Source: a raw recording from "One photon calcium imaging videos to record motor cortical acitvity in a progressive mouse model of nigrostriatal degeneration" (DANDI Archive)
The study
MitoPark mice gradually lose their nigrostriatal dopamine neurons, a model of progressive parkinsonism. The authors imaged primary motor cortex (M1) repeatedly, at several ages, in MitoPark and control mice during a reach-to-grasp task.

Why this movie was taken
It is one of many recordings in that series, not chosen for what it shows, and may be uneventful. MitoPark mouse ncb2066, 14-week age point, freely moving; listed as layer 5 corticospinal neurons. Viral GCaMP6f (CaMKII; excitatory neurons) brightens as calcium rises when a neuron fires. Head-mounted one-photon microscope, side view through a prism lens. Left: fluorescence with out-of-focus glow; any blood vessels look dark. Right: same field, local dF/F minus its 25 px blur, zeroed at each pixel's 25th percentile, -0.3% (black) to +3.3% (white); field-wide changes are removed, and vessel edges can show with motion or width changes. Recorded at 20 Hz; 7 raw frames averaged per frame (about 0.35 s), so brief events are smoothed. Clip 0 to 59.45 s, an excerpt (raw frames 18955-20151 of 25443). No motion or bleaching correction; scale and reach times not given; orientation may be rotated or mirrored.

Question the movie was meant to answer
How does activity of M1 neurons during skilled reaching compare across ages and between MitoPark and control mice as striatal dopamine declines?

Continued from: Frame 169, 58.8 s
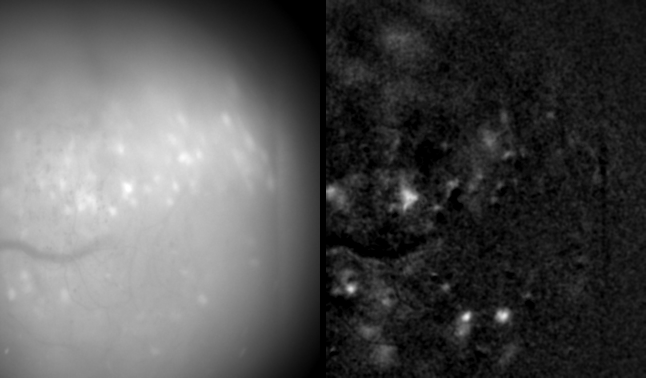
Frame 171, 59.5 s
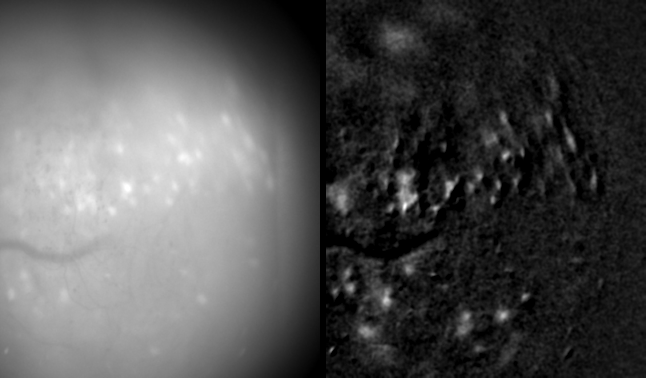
Deep-layer activity shifts back toward the vessel as the two distant neurons wind down. Both lose calcium from 58.8 to 59.5 s, but unequally: the one nearer the vessel's open end loses about 40% and its compact peak, while the glow beside it persists, and the other loses about 20%. A common input may be fading, although growing tissue motion may exaggerate the loss.

Three deep sources rise in their place: one next to the vessel and one farther out by 59.1 s, then a third by 59.5 s. The first and third have no clear resting soma in the raw fluorescence, which favours firing over displacement. The second sits at the edge of a bright soma, so movement may contribute. A far superficial source strengthens too. It lies about one source-width from the one active at 46.9 s, so it is probably a different cell or dendrite.

Band cells show stronger paired edges, so their brightening is largely tissue shift. The vessel's darkening, with a bright deep margin, has the size expected from the same shift toward the band, and its width has not clearly changed, so dilation is not needed to explain it. The clip ends with this sparse turnover continuing, and no link to reaching established.

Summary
Pyramidal neurons in motor cortex integrate thalamic, cortical and neuromodulatory input. When they spike, calcium enters and GCaMP6f brightens. Here firing stayed sparse and kept changing hands among a dense band of somata, scattered neurons across the vessel (probably deeper) and soft sources on the band's other side. About 40 sources were active at some time, and about half of them came back for another bout, so the turnover drew on a recurring set. At 0 s three deep neurons were active. One deep cell, firing in two bouts, one band cell and a soft band source then held raised calcium before winding down by 9-13 s. A pair flanking the vessel lit together at 18.9 s and diverged by 21.0 s; its deep-side member led again at 25.9 s, almost without its partner. A deep cluster fired at 28.7 s, then activity moved superficially by 30.8 s and returned to deep cells by 34.6 s. One band neuron led near 33, 42 and 48.6 s. Superficial, band and distant deep sources were active together at 46-47 s. One deep neuron dominated at 55.6-57.0 s, and several others were active at 59.5 s. Tissue repeatedly shifted, probably with body movement, so paired-edge brightening in the band was not counted as recruitment. Onsets were no more bunched in time than independent sources would give, and did not cluster around tissue shifts.

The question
This movie does not answer the question. It covers one MitoPark mouse at one age, with no reach times or dopamine measurement. It contributes only a baseline description: at 14 weeks M1 neurons still produce clear calcium signals, with small, changing active sets (0.0, 18.9, 28.7, 46.9 and 59.5 s) and some cells elevated for several seconds. Other clips of the same length give scale: counted the same way, this one has 41 active sources, this mouse's 18-week clip 108 and a control's 14-week clip 133. The two clips from one MitoPark mouse differ widely and the later one has more, so labelling, focus and behaviour could account for such counts and they cannot be read as an effect of dopamine loss. Signals typically take about 1.4 s to halve here and at 18 weeks, and 1.05 s in the control, too few animals to compare. Removal of field-wide changes would hide any population-wide rise, and motion contaminates the band (28.7 and 59.5 s). Layer 5 identity is also unconfirmed here: CaMKII labels excitatory neurons broadly, and the orientation is not given.

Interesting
1. The two sources flanking the vessel brighten together at 13.6 and 18.9 s, then diverge by 21.0 s. The deep-side one peaks again at 25.9 s with almost no rise in its partner, and the partner rises alone near 34.3 s. Each can be active without the other, so they are probably two neurons with partly shared input. Confidence is fairly high for the dissociation, moderate for its cause. Correlations across the full recording, plus two-photon reconstruction, would test this.

2. One superficial source has four bouts at the same site, peaking at 13.6, 19.9, 32.5 and 46.5 s, and takes 2.1-2.8 s to halve each time, slower than most sources here. It could be an apical tuft with prolonged dendritic calcium, or an out-of-focus cell. The glow at 59.5 s lies about one source-width away and is probably another source. Confidence in recurrence is high; in identity, low. Sparse labelling with two-photon imaging would decide.

3. A band neuron and a softer source on its deep side are active together near 32, 42-43 and 48.6 s, but the band neuron fires without it near 16 and 23 s. That fits two cells sharing some inputs, or a process that follows only some bouts of firing. Confidence in the repeated pairing is moderate, in its cause low. More bouts from the full recording would test it. The vessel's darkening at 59.5 s, by contrast, matches tissue displacement and gives no evidence of dilation.

